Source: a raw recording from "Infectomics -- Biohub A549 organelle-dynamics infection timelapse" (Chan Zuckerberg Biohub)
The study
The archive films live A549 human lung adenocarcinoma cells carrying fluorescent reporters, in 3D over time, on a combined label-free and light-sheet microscope (Mantis), with or without virus. With this marker there are 45 dengue virus fields (MOI 5, five wells) and 9 uninfected fields (one well).

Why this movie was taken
It is one field of that collection, not chosen for what it shows, and may be uneventful. Dengue virus, MOI 5. Left panel: fluorescence, green = TOMM20 (mitochondria), magenta = pAL40, a viral infection reporter. The record does not explain how pAL40 works; from general knowledge, flavivirus sensors of this kind are anchored in the endoplasmic reticulum and move into the nucleus once the viral protease cuts them. Right panel: label-free phase of the same field, one plane. There are 67 frames, 30 min apart, from 4 h to 37 h after infection (taking the archive's hours post perturbation as the first frame); 0.227 µm per pixel. Fluorescence is a projection that may not span the cells' whole depth, shown at gamma 0.7 with fixed contrast; the brightest parts can saturate. Bleaching, drift and focus are uncorrected. Fields of one well can overlap.

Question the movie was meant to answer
No specific question is stated; broadly, do the reporter's location and brightness, the mitochondria and cell shape change over time after adding dengue virus, and if so when and in which cells?

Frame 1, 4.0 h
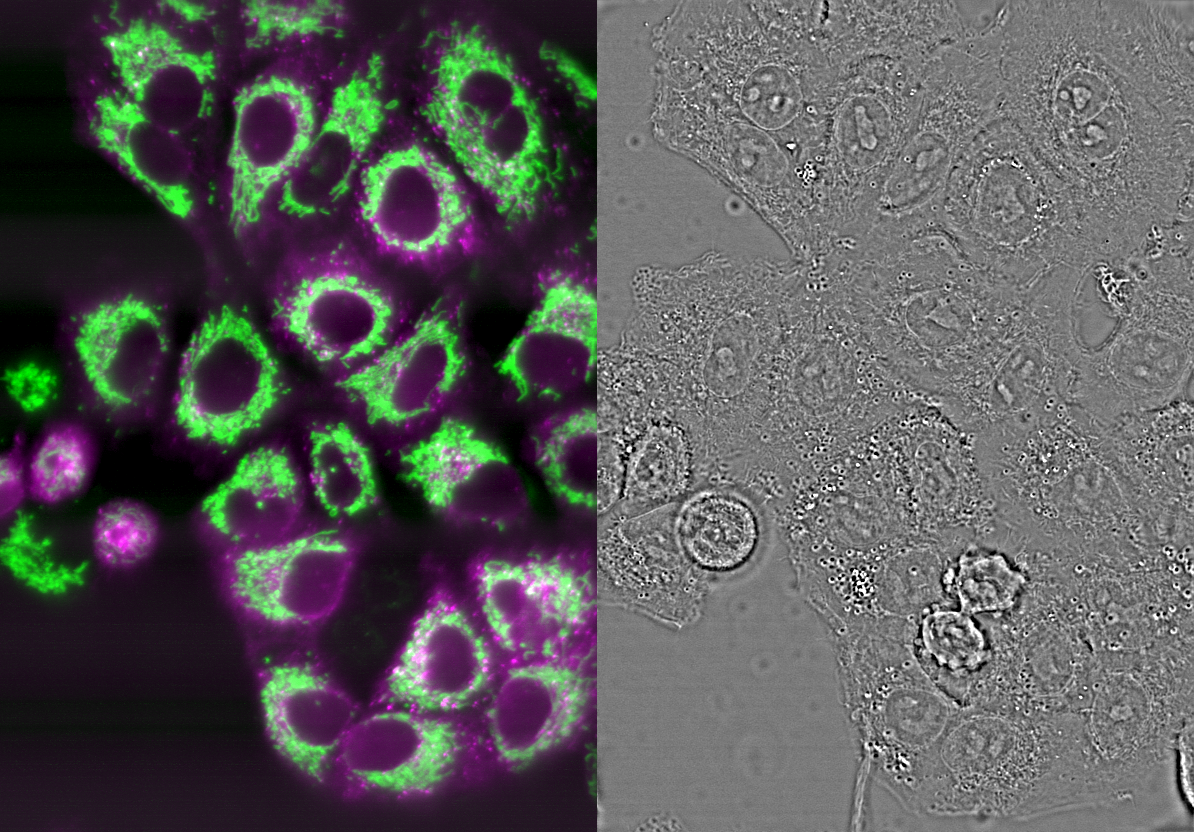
These A549 cells, an epithelial line derived from lung carcinoma, form a flat island with free edges, each cell wrapping its nucleus in mitochondria. TOMM20, a receptor of the outer-membrane import machinery, outlines that network. From other work, dengue enters by endocytosis, releases its RNA from endosomes and translates a polyprotein at the ER, where NS2B-NS3 protease helps cut it. Replication then remodels ER membranes, the protease is reported to cleave mitofusins in A549 cells and so impair mitochondrial fusion (PMC4696832), and NS4B has been reported to affect fission. If pAL40 is an ER-tethered protease sensor like one published for dengue (PMC9640912), cleavage should move its signal into nuclei, timing infection cell by cell.

At 4 h most cells look intact: they are spread, with clear nucleoli in phase, and their mitochondria form dense perinuclear networks of short tubules and grains. pAL40 lies mainly in cytoplasmic haze and puncta, with faint, even nuclear signal. No nucleus stands out strongly, consistent with too little protease yet, though the dim nuclear level may be baseline or out-of-focus light. Expression already varies between cells, so each needs its own reference. A rounded, reporter-bright cell beside the island may be dividing or poorly attached; two rough, blebbing bodies joined to each other over it could be daughters finishing a division or dying cells. Neither can be attributed to virus this early.

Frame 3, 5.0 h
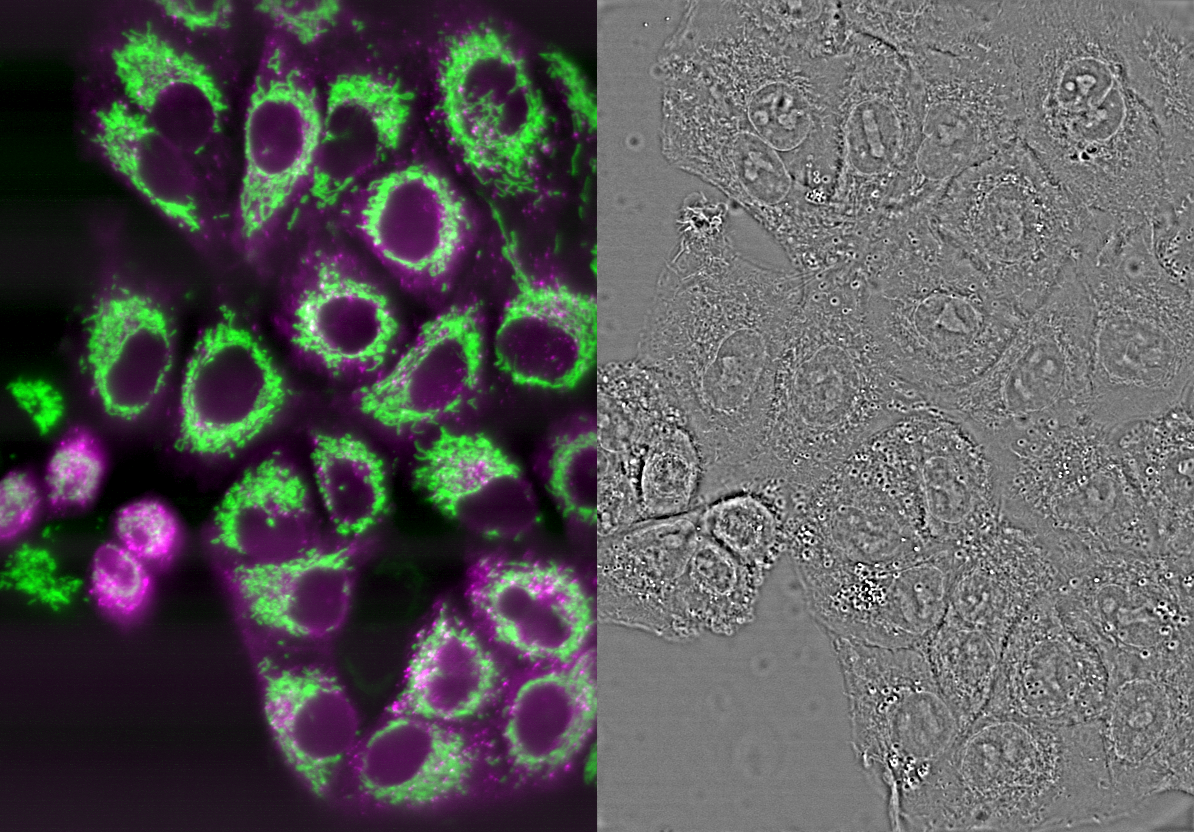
The rounded, reporter-bright cell beside the island was in mitosis: it became two small touching cells by 4.5 h, and by 5 h these daughters are flattening with interphase-like nuclei. Mitochondria are present in both, and pAL40 surrounds nuclei that are not selectively filled. Their brightness probably reflects strong expression in compact cells rather than protease activity.

The two blebbing bodies also prove to be survivors: by 4.5–5 h a pair of flat, nucleated cells occupies their place, so they were probably daughters blebbing as they finished cytokinesis, and they have now respread. Both are nearly dark in fluorescence, so some cells here carry little of either reporter and cannot be scored for infection.

Elsewhere, pAL40 remains cytoplasmic and punctate without a clear nuclear rise, and mitochondria shift locally but keep their perinuclear networks. Cells therefore still divide and reattach after virus addition, with no detectable protease response yet; whether these particular cells are infected is unknown.

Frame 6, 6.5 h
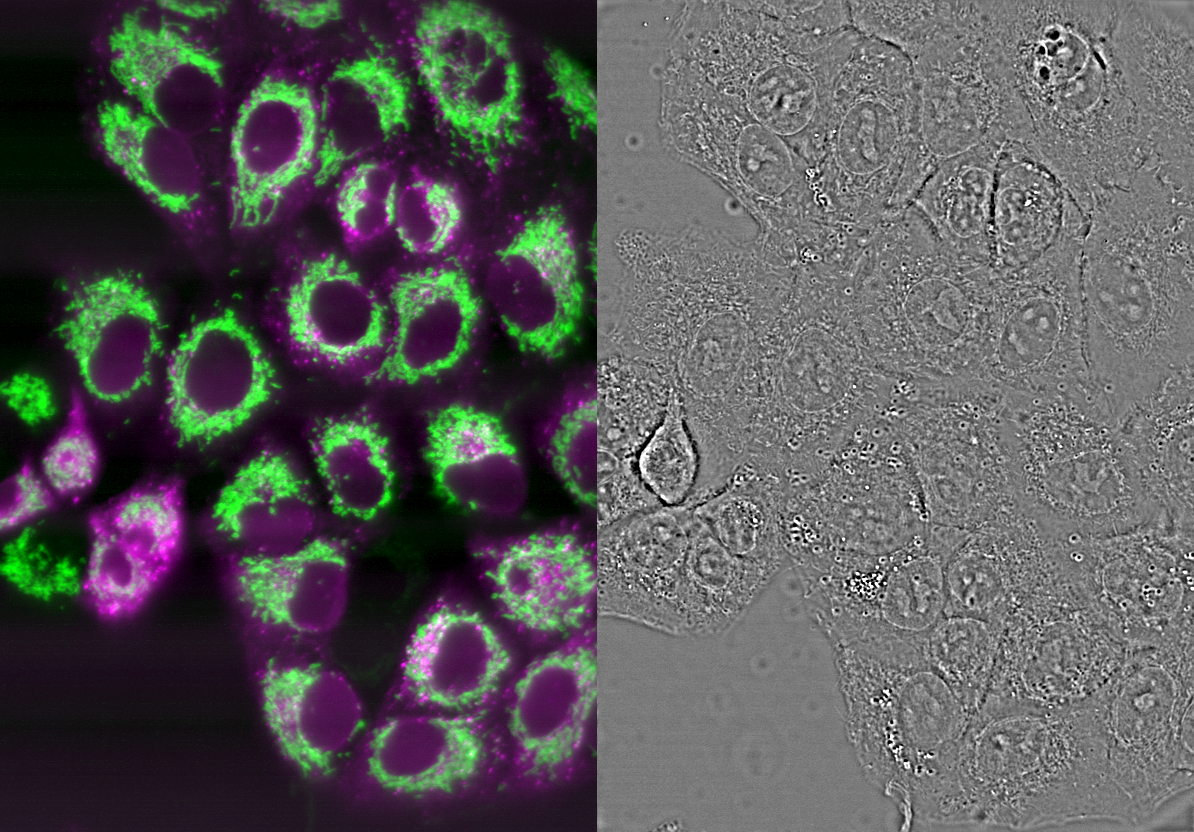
A cell inside the island completes mitosis over this interval. At 5.0 h it is flat, with a ring of mitochondria around its nucleus. By 5.5 h it has rounded up and its mitochondria are scattered around the periphery, by 6 h it is two daughters, and by 6.5 h both are respreading with nuclei again visible. Both inherit mitochondria, which now form crescents on the outer sides of the new nuclei.

pAL40 brightens as this cell rounds, although it was dim beforehand, and stays strong in the small daughters without filling their nuclei. This supports compaction rather than protease activity as the cause: rounding packs reporter-bearing membrane into less area, and mitosis probably reorganises the ER too. A brief pAL40 rise is therefore not an infection signal.

Beside the island, the earlier daughters keep spreading and a bright neighbour draws out into a teardrop, probably moving; their nuclei remain dimmer than their cytoplasm. Elsewhere no nucleus fills and mitochondrial networks persist, so no protease response is detectable yet.

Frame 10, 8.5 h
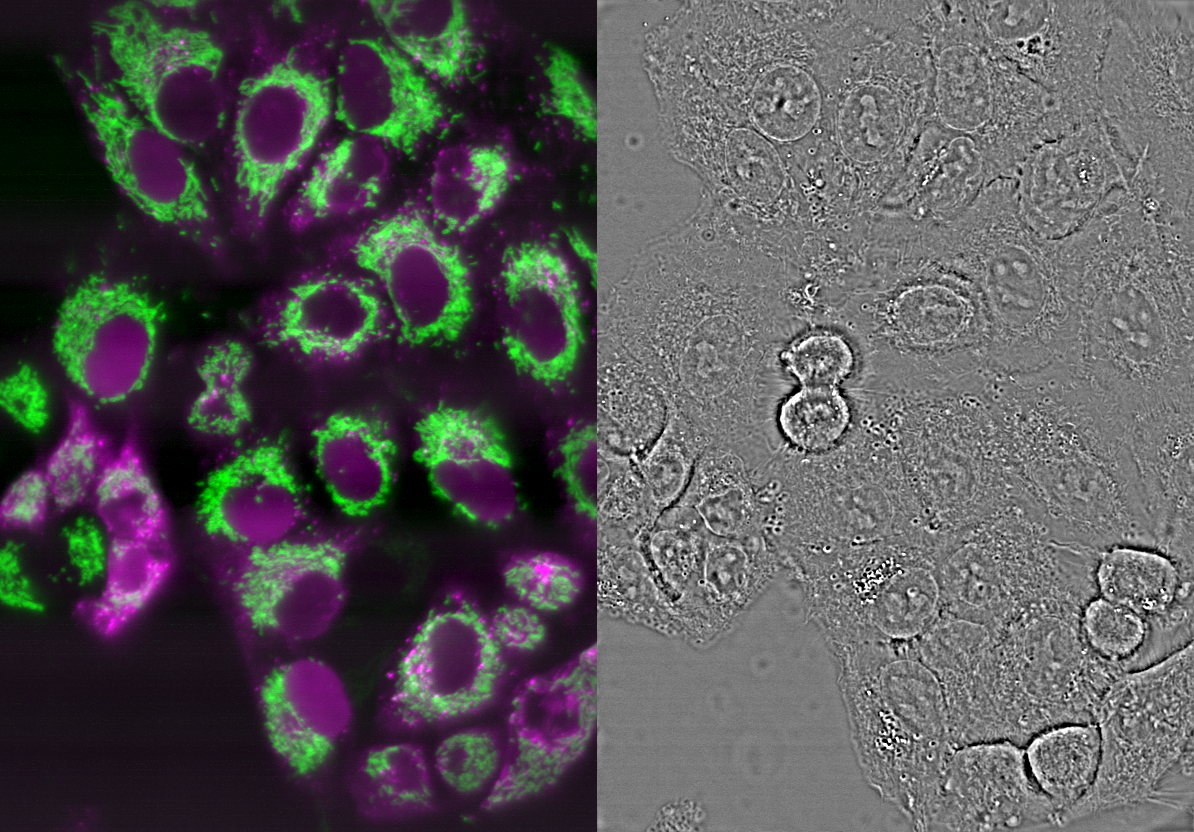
The island is dividing in a burst. Four cells complete mitosis: one TOMM20-bright, pAL40-poor cell beside the island rounds by 7.5 h and splits, two cells in the lower island round or swell by 8 h and are pairs by 8.5 h, and a central cell goes from flat with a perinuclear mitochondrial ring to an hourglass of two daughters within one 30-min step. Mitochondria disperse and are shared between daughters, so virus exposure has not blocked division here.

More interesting for infection, pAL40 rises in the nuclei of a few interphase cells: one at the island's left edge, one at its lower edge and a flat cell in the middle. The increase is clear from about 7.5–8 h, and by 8.5 h these nuclei are about 1.5 to 1.9 times as bright as at 6.5 h, without rounding, so compaction does not explain it, while a central neighbour's nucleus stays dim. Nuclei in uninfected fields stay at about half the perinuclear level at this age, so expression or bleaching alone is unlikely, and an ER-tethered sensor of this kind began to enter nuclei about 8 h after dengue infection in other cells (PMC9640912). This is probably the first protease cleavage releasing reporter; persistence would decide. Their mitochondrial networks look unchanged.

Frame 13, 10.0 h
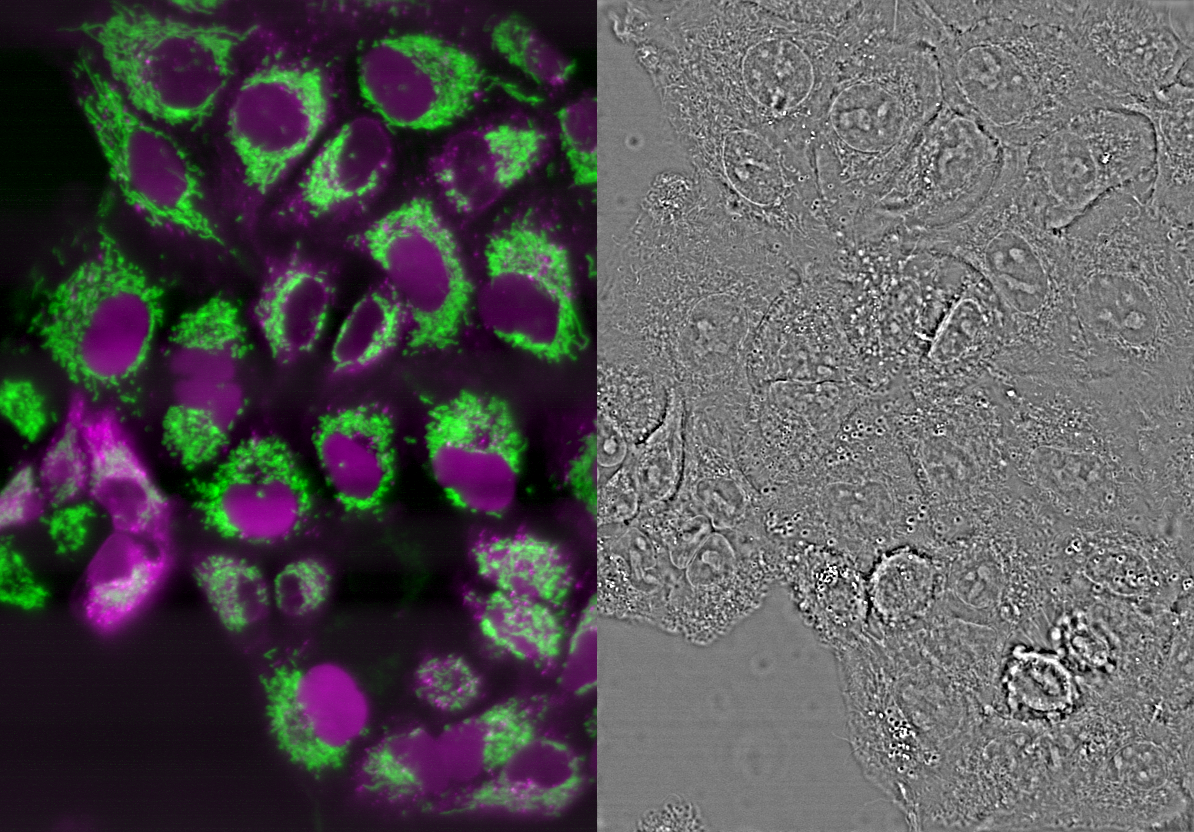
Nuclear pAL40 is persisting and strengthening, which favours real reporter release over focus flicker. The lower-edge nucleus is now about two and a half times as bright as at 5.5 h, and a flat cell in the middle matches it. Two more middle cells, whose nuclei were among the dimmest, have caught up with the left-edge cell. From other work, early polyprotein translation by about 10 h is plausible, so protease cleavage fits, and uninfected fields show no such filling at this age. These cells keep their mitochondrial networks.

Division offers a useful test. The hourglass cell's two daughters fill their nuclei by 9.5 h, as if they had inherited freed reporter and imported it after the envelopes re-formed. A neighbour above them rounds at 9 h and divides by 9.5 h, yet its daughters' nuclei stay dim, so leaving mitosis does not by itself cause filling. A cell near the lower-left edge rounds at 9.5 h and is a pair by 10 h.

A flat, reporter-rich cell at lower right contracts abruptly after 9.5 h, leaving rough, blebbing bodies: division or death, still unresolved.

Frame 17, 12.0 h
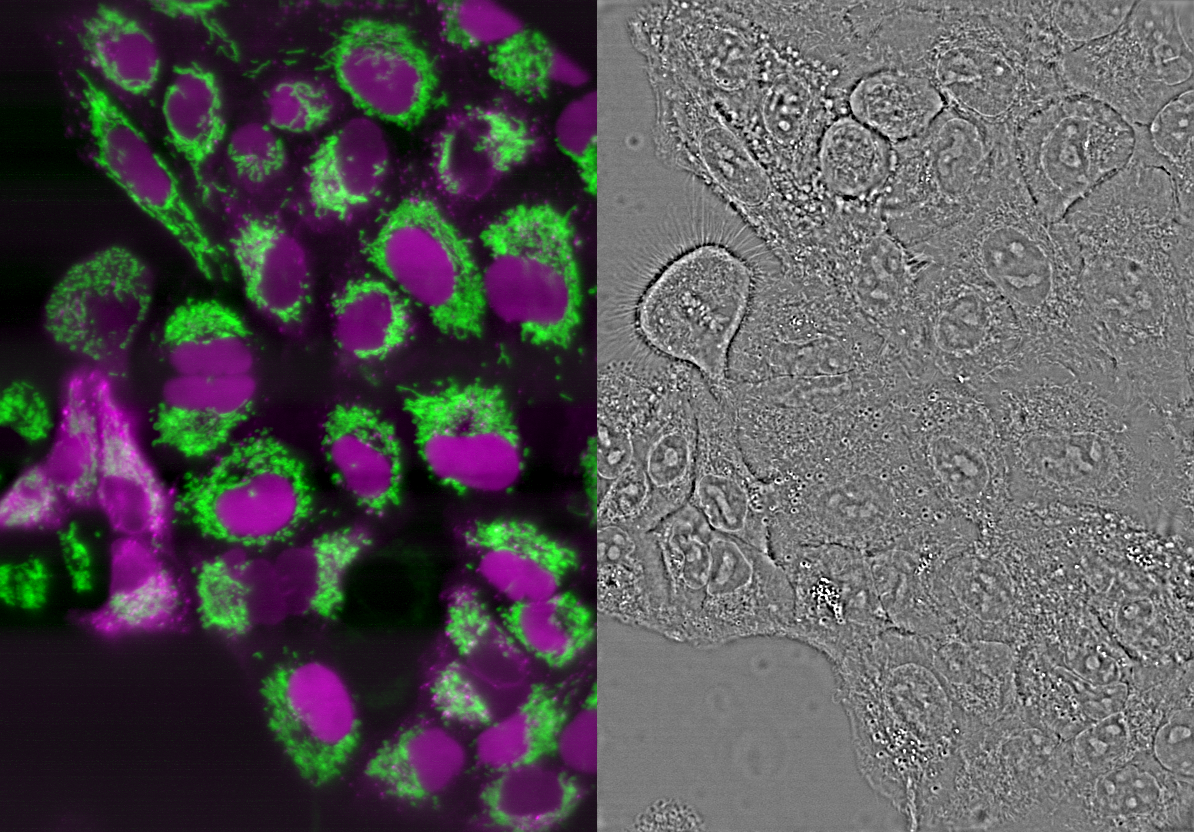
Nuclear pAL40 is spreading to more cells, and mitosis now shows that this pool is freely diffusible. The left-edge cell keeps its filled nucleus until 11.5 h. By 12 h it has rounded on fine retraction fibres, its mitochondria have dispersed and the nuclear signal has faded into the cell, probably because envelope breakdown let soluble reporter out. A nucleus-positive cell can therefore still enter mitosis.

Two upper cells round at 11 and 11.5 h, and each is a pair half an hour later. The lower-right blebbing bodies respread as two nucleated daughters by 10.5 h, so that was division, not death.

The central daughters whose nuclei were dim at 10 h fill gradually over 11–12 h, as does a lower-right pair, so their dimness was only a delay. The reporter-bright cells at left still hold much pAL40 in the cytoplasm. In uninfected fields cells also divide, yet their nuclei keep about half the perinuclear pAL40 level at this age, so slow import after division or baseline nuclear reporter cannot explain such widespread filling; protease cleavage is the better reading. Interphase mitochondrial networks persist.

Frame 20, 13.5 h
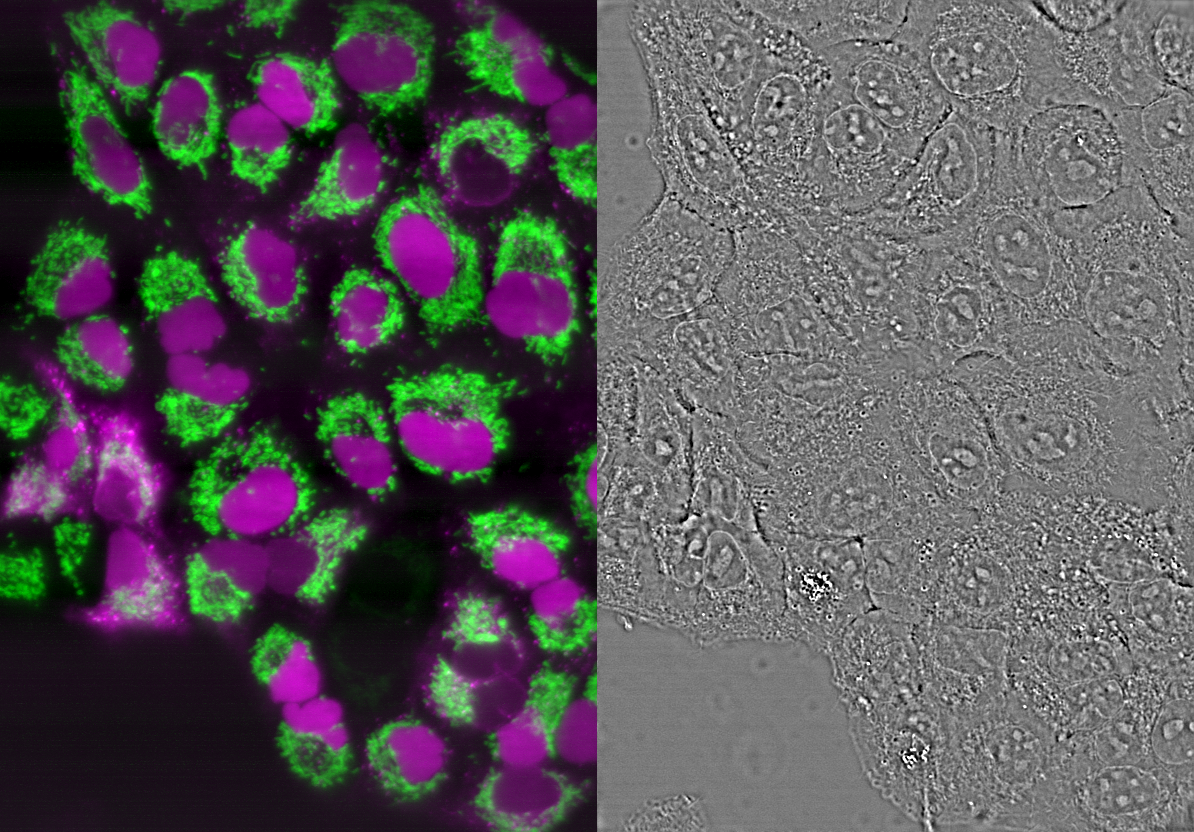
The two most nucleus-positive cells finish dividing, and their daughters quickly recover the nuclear reporter. The left-edge cell pinches into an hourglass at 12.5 h with its pAL40 dim and diffuse. By 13 h both daughters have filled nuclei, which persist as they flatten. The lower-edge cell repeats the cycle: it rounds at 12.5 h with pAL40 spread through it, and by 13 h is two daughters with bright nuclei. Mitochondria are shared between each pair and regather beside the nuclei.

This supports a freed, soluble pool that leaks out at envelope breakdown and is probably re-imported by a nuclear localisation signal. Recovery therefore need not mean new protease cleavage. The upper pairs' nuclei brighten more gradually over 12.5–13.5 h.

Filling is still not universal: an upper-right cell and a lower-right cluster keep dim nuclei, and the reporter-bright left cells retain much cytoplasmic pAL40. Such variation could reflect infection timing or expression. Interphase mitochondria show no clear collapse or fragmentation.

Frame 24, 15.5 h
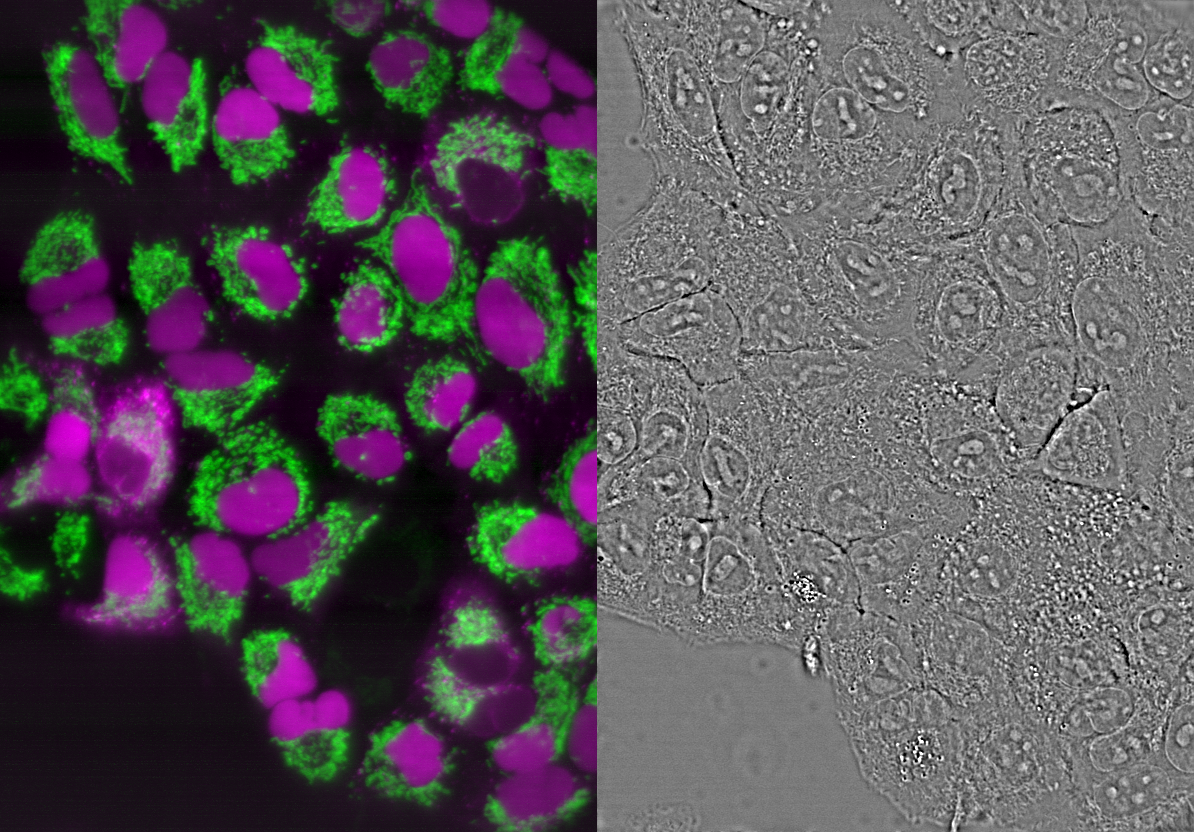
Some of the reporter-rich left cells now shift pAL40 into their nuclei without dividing, the clearest sign so far that the tethered pool is being released. In two of them the nuclei brighten steadily from 13.5 to 15.5 h while the surrounding reporter thins, which fits cleavage and import better than rising expression alone. Their larger neighbour, equally reporter-rich, keeps a dark nucleus. The upper-right cell does too, with pAL40 tracing its nuclear rim, as expected for uncleaved reporter in ER and nuclear envelope. These holdouts may be uninfected or infected later.

A central cell repeats the mitotic reset: its filled nucleus persists until 14.5 h. By 15 h it has rounded, with pAL40 dispersed and its mitochondria scattered as short, separate tubules, and by 15.5 h two daughters have filled nuclei. Import therefore takes under 30 min here. An upper cell also rounds at 15 h and has divided by 15.5 h. Interphase mitochondria remain perinuclear, so scattering tracks mitosis rather than visible viral damage.

